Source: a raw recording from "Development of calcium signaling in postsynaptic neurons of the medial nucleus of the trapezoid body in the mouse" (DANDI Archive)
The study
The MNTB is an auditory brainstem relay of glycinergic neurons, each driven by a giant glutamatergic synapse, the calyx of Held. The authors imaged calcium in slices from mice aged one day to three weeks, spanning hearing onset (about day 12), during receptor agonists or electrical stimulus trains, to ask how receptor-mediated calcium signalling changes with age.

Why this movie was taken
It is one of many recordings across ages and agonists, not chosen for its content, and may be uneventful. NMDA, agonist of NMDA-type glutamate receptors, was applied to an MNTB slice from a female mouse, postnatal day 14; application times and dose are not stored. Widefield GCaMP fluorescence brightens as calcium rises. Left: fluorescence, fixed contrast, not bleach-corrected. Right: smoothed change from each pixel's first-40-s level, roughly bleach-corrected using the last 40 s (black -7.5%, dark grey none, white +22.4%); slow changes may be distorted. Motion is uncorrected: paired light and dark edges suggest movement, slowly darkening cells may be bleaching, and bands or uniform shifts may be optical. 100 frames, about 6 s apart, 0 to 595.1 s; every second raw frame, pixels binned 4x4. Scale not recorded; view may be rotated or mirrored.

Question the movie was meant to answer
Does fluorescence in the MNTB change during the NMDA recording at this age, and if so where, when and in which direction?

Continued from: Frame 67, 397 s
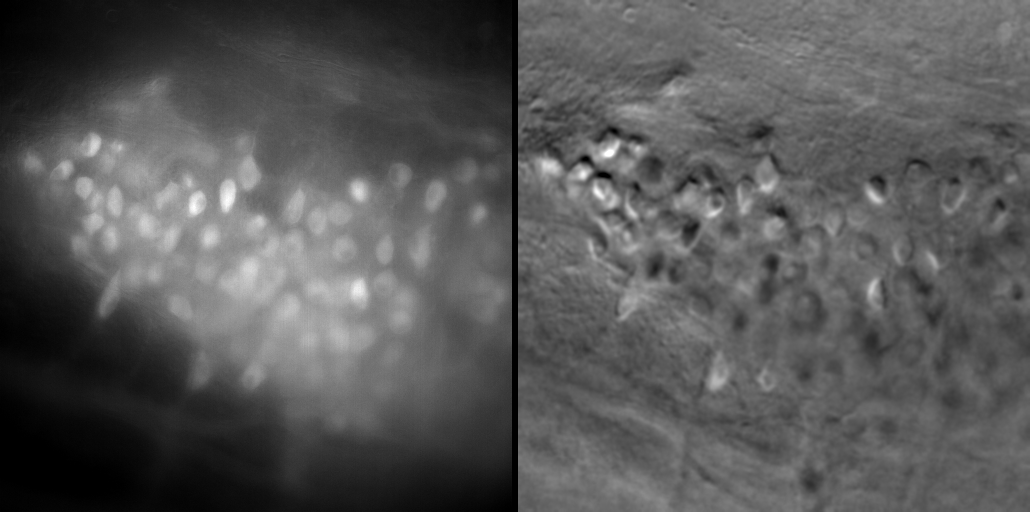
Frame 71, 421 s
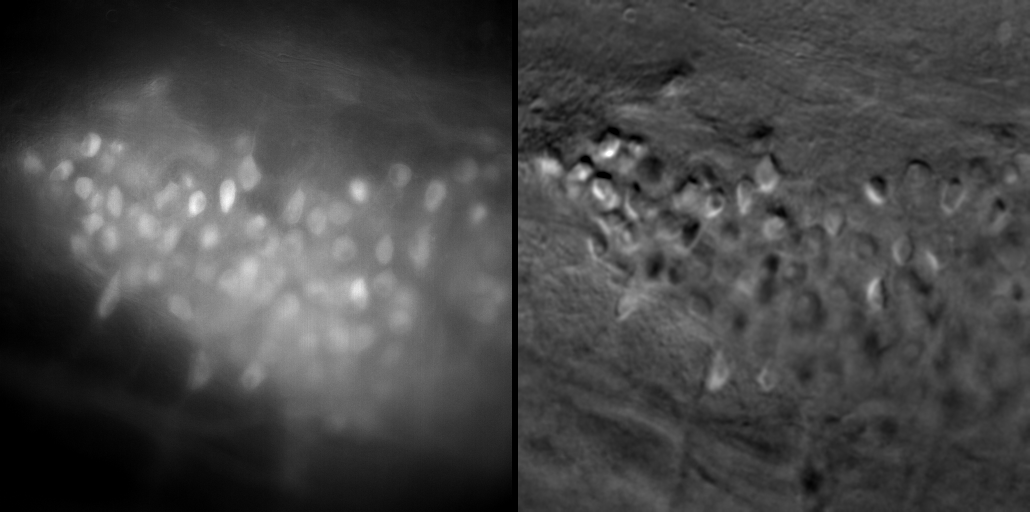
The MNTB neurons finish their rapid loss of calcium signal between 397 and 421 s, with no new whole-cell rise. The typical soma falls by another 2-3% and ends slightly below its starting brightness; the ring-shaped soma inside the nucleus goes from about 3% to just under zero, and the blurred ring-like soma on the deeper side stays a dark-rimmed profile that sinks a little further. Extrusion and buffering have probably brought most cells close to resting calcium. Fluorescence that drops below its starting level cannot be read as calcium below rest, because bleaching or a slow focus change now contributes. The pear-shaped and spindle-shaped border cells remain several percent above baseline, so they recover more slowly or have changed focus.

The dim tissue on both sides of the nucleus darkens abruptly between 415 and 421 s, while the middle of the cell cluster changes much less. This repeats the earlier optical swings and gives no reason to infer a calcium fall in axons or glia. The crescents on the sharply focused somata barely change, so the tissue has probably settled in its displaced position.

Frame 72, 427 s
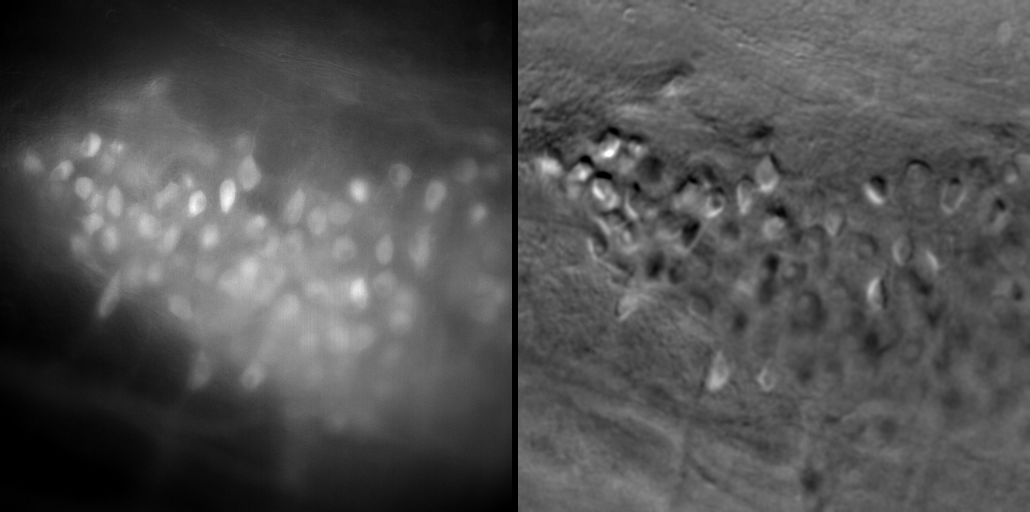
The MNTB neurons do not visibly change their calcium between 421 and 427 s. The pear-shaped border cell and its smaller neighbour keep their signal, the blurred ring-like soma on the deeper side stays dark-rimmed, and no other soma brightens as a unit. This pause fits a population that has largely recovered, with entry and extrusion probably near balance, though one 6-s step cannot show whether NMDA is still present.

The dim tissue around the nucleus and the margin of its deeper, hazier part lighten together, undoing the dimming seen at 421 s. The added light is large on either side of the nucleus and almost absent through its middle, whatever tissue lies there, so it is not a uniform veil over the field; it follows the imaging field rather than anatomy, as an illumination or stray-light fluctuation would. Calcium in axons or glia is therefore an unlikely source. Dark deeper somata keep their contrast with this lighter surround, so they give no sign of renewed calcium entry.

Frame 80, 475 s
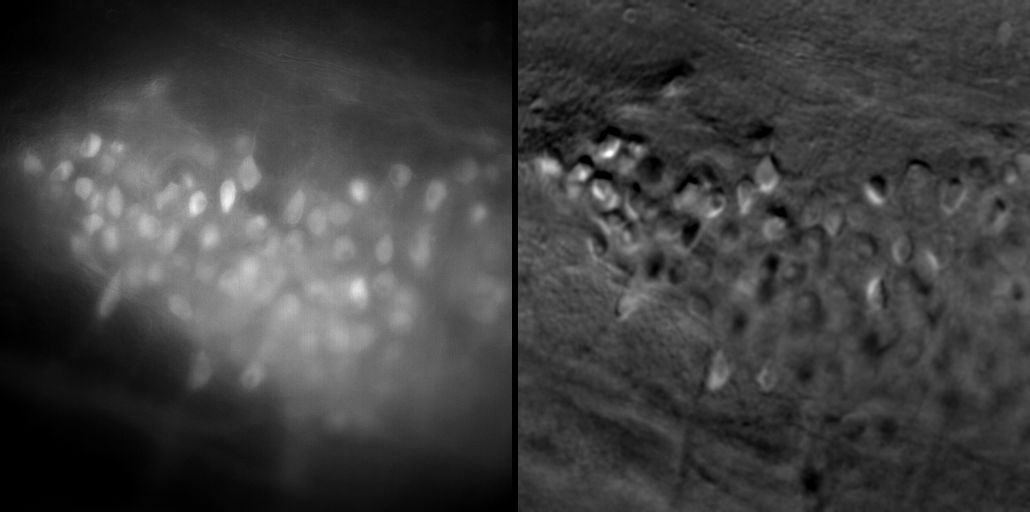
The MNTB neurons show no convincing new whole-cell calcium rise from 427 to 475 s, but their fluorescence keeps sliding slowly, by about 2% in a typical soma. The last of the calcium clearance could contribute, and so could bleaching or focus loss, since most cells are already below their starting brightness. The pear-shaped border cell loses signal at a similar rate yet stays lighter than the tissue around it, as does its smaller neighbour. Poor clearance or sustained entry, perhaps in a neuron stressed by slicing, would keep the pear-shaped cell bright, but it also looks crisper than at the start, so movement into focus probably contributes. Crescents and paired edges barely change, so the slice has largely settled.

The only abrupt change comes between 469 and 475 s, when the dim tissue on both sides of the nucleus darkens sharply and the bright cell cluster much less. This repeats the earlier swings and again fits a small loss of stray light better than a calcium fall in axons or glia.

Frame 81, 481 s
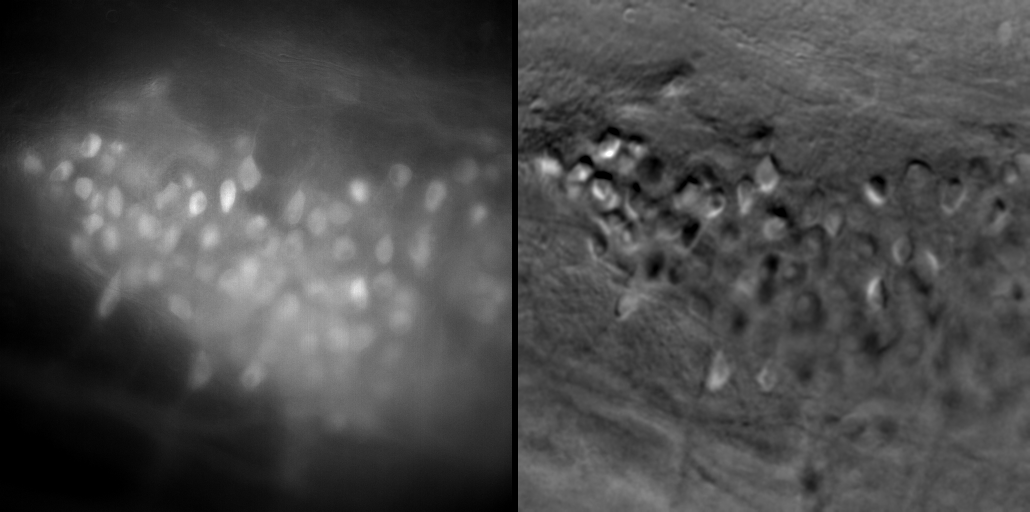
The MNTB neurons do not visibly change their calcium between 475 and 481 s. The pear-shaped border cell and its smaller neighbour keep their signal, the sharply focused somata hold the same crescents and paired edges, and no other soma brightens as a unit. The quiet late state therefore continues, with calcium entry and removal probably near balance, although this step cannot show whether NMDA remains in the bath or its receptors have desensitized.

The dim tissue on both sides of the nucleus and the deeper, hazier neuropil lighten together, undoing the 475 s darkening. The dark deeper somata become a little less dark along with their surroundings, which is no evidence of renewed calcium entry. A smooth, rapidly reversing shift across fibres and cell borders again suits stray light better than calcium in axons or glia, and the somatic pattern outlasts it.

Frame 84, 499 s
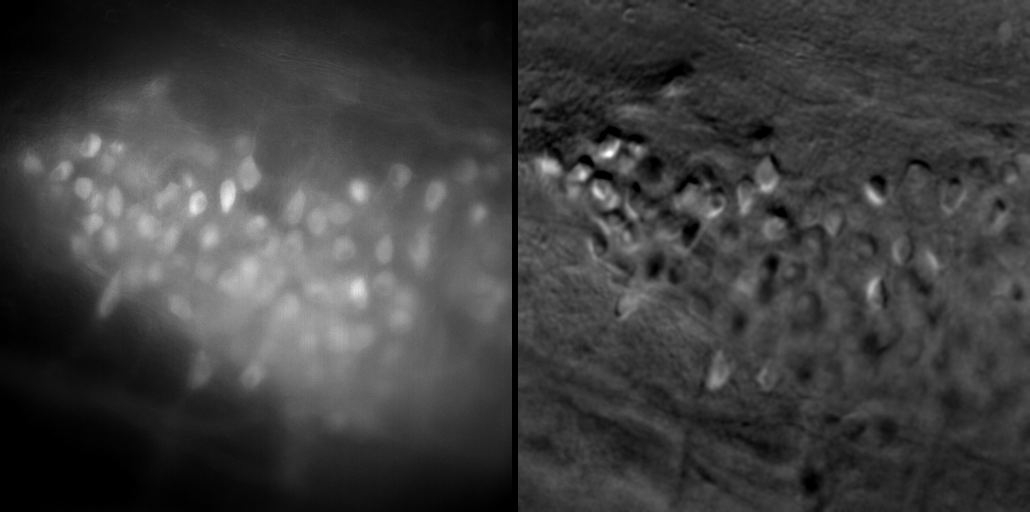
The MNTB neurons show no new whole-cell calcium rise between 481 and 499 s, so the quiet late state continues. The pear-shaped border cell and its smaller neighbour still stand out from the tissue around them, and the sharply focused somata keep the same crescents and paired edges. The deeper somata look darker by 499 s, but their surroundings darken by a similar amount and their outlines are preserved, so this is no evidence of further calcium removal in those cells. Calcium entry and extrusion are probably still near balance, whether NMDA has washed out or its receptors have desensitized.

The dim tissue on both sides of the nucleus and the deeper neuropil lose signal together, beginning by 493 s and continuing to 499 s. This takes two steps rather than one, but it again crosses fibres and cell borders and is strongest where baseline fluorescence is low, so a loss of stray light remains likelier than a calcium fall in axons or glia.

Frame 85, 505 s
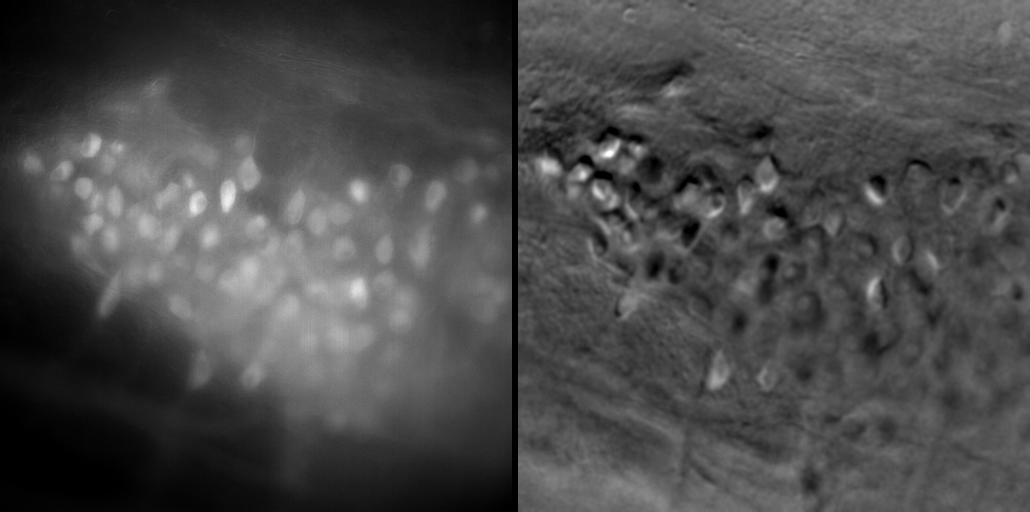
The MNTB neurons do not visibly change their calcium between 499 and 505 s. The pear-shaped border cell and its smaller neighbour keep their signal, no other soma brightens as a unit, and the sharply focused somata hold the same crescents and paired edges, so the slice has not moved appreciably either. The quiet late state continues, with calcium entry and removal probably near balance; this step cannot tell NMDA washout from receptor desensitization.

The dim tissue on both sides of the nucleus and, more weakly, the deeper neuropil lighten within this one step, undoing the darkening seen by 499 s. Dark deeper somata keep their outlines and lighten only about as much as the tissue around them, which supports the earlier reading that their darkening at 499 s was not extra calcium removal. Returning stray light explains this better than synchronous calcium entry into axons or glia, since the shift again crosses fibres and cell borders.

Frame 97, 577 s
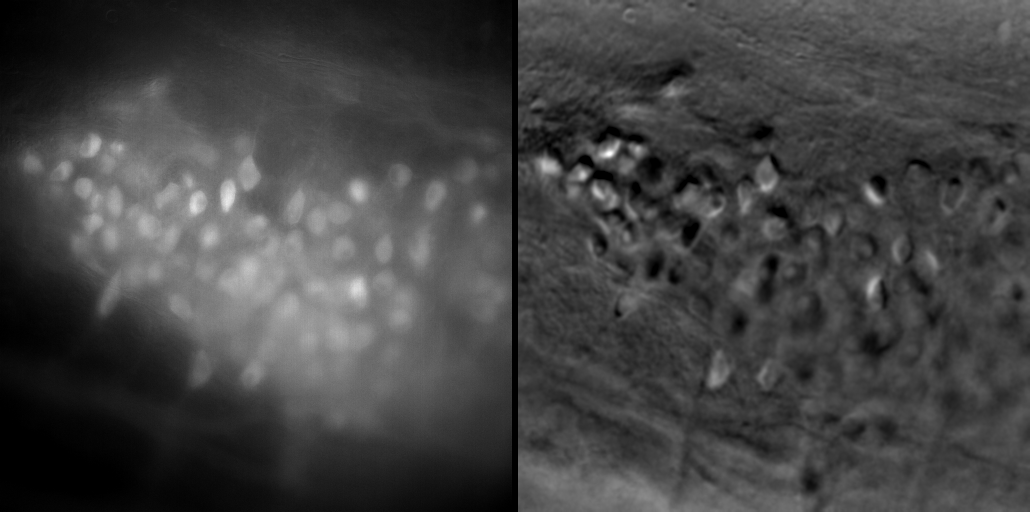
The MNTB neurons stay in their quiet late state from 505 to 577 s, with no new whole-cell calcium rise. Raw fluorescence slides by a further 2-3% in nearly all cells together. The spindle-shaped border cell fades by about the same amount, leaving a dark spot at one end, so its loss is probably not a cell-specific calcium change; shared bleaching or slow focus drift explains it, with slight displacement giving the lopsided pattern. The pear-shaped border cell and its smaller neighbour still look lighter than other cells, and the crescents on sharply focused somata barely change, so the slice is nearly still. The surrounding tissue fluctuates and ends darker, again across fibres and cell borders, so stray light remains the likelier cause.

The common rise at 168-174 s, the later recruitment that peaked near 300 s and the fall through about 420 s therefore remain the best evidence for an NMDA response, and they involved much of the nucleus rather than a few cells. Because the bleach correction relies on the final 40 s, the present flatness cannot prove that calcium has fully returned to its starting level.

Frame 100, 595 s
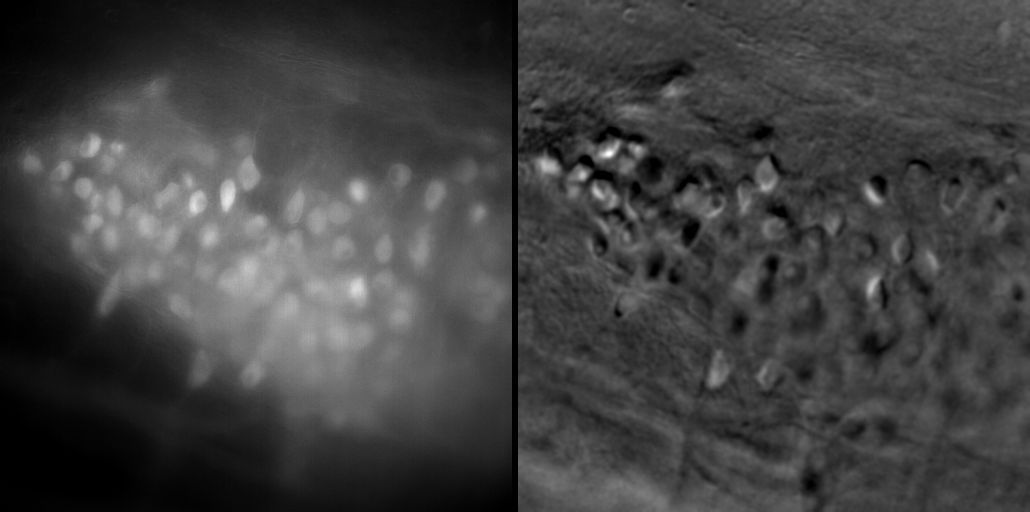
The MNTB neurons end the recording in their quiet late state: no soma brightens or fades as a unit between 577 and 595 s, and the pear-shaped border cell and its smaller neighbour stay lighter than their surroundings. Calcium entry and removal are probably near balance in most cells, though the bleach correction assumes stability over these last seconds, so a slow drift could be hidden. The sharply focused somata keep their edge pairs, which suggests a lasting displacement rather than ongoing signalling.

The surrounding tissue dims at 589 s and recovers by 595 s while the somatic pattern holds, one more brief swing that fits stray light better than calcium in axons or glia.

Over the whole movie, calcium therefore rises in much of the nucleus: many somata step up together at 168-174 s, others join over the next two minutes, the total peaks near 300 s, and most of the rise is gone by about 420 s. That is compatible with NMDA-driven entry at P14. Without application times or a recording without agonist, a contribution from spontaneous or network activity cannot be excluded, although the shared onset makes unrelated spontaneous firing an unlikely main cause.

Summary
MNTB principal neurons normally receive calyceal glutamate. NMDA receptors admit calcium when depolarization relieves magnesium block, voltage-gated channels can add to the entry, and extrusion and buffering then lower it. Here most GCaMP-expressing somata stay flat at first; one small soma rises alone from about 60-66 s and peaks at 102-108 s, and another climbs from about 126-132 s. At 168-174 s many somata across the nucleus step up almost together, by roughly 5-14%. Others join later: a ring-shaped soma inside the nucleus rises from about 186-192 s to a plateau near 15%, and some deeper somata rise only by 283-313 s. The whole nucleus, haze included, peaks about 8% above its start near 288-300 s, recedes slowly, then falls fast through 373-421 s. Afterwards fluorescence drifts below its starting level, probably through bleaching or focus loss. The slice slides from about 175 s, leaving lasting edge pairs, and the tissue on both sides of the nucleus shows rapid swings, probably optical, that scarcely touch its middle.

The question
Yes. Fluorescence rises across much of the MNTB, with a common onset at 168-174 s, slower recruitment until about 300 s, and recovery of most of the rise by about 420 s. About half of the followed somata share the first step, and about three-quarters of bright spots stand more than 3% above baseline at 289 s. The ring-shaped soma is the clearest late example: near baseline until 180 s, about 14% up at 234 s, still about 8% up at 367 s and back to its start by 421 s, in raw fluorescence too. Following the tissue shift does not remove these rises, and bleaching acts in the opposite direction. Five other agonist recordings from the study (NMDA at P7, P14 and P21, AMPA at P14) also turn upward at about 150-175 s, which supports timed agonist as the cause. Application times are not stored and no agonist-free recording was available, so NMDA is probable rather than proven. One recording cannot show whether the response is weak for its age.

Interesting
First, sharply focused and border somata rise together, while blurred cells in the middle and deeper part join up to two minutes later. Drug penetration, different receptor number or magnesium block, or recruitment by firing neighbours could explain it. I am confident in the two phases, less so in a depth order. Timed NMDA puffs, APV and tetrodotoxin in a motion-corrected recording would test it.

Second, patches in the fibrous tissue on one side of the nucleus brighten by 4-5% at 162 s, a frame before the somatic step, and lose about half of that by 240 s. Axons, glia or blurred neuropil could be responding first, or the tissue could be shifting focus. My confidence that this is calcium is moderate to low; a cell-type-specific indicator with confocal imaging could decide.

Third, the pear-shaped border cell takes the common step at 168-174 s, so it is a responder, but it remains lighter than other cells to 595 s. It could clear calcium poorly or be stressed. It also looks crisper in raw fluorescence at the end than at the start, so movement into focus probably contributes. Focal stacks, a calcium-insensitive marker and a viability dye would separate these.

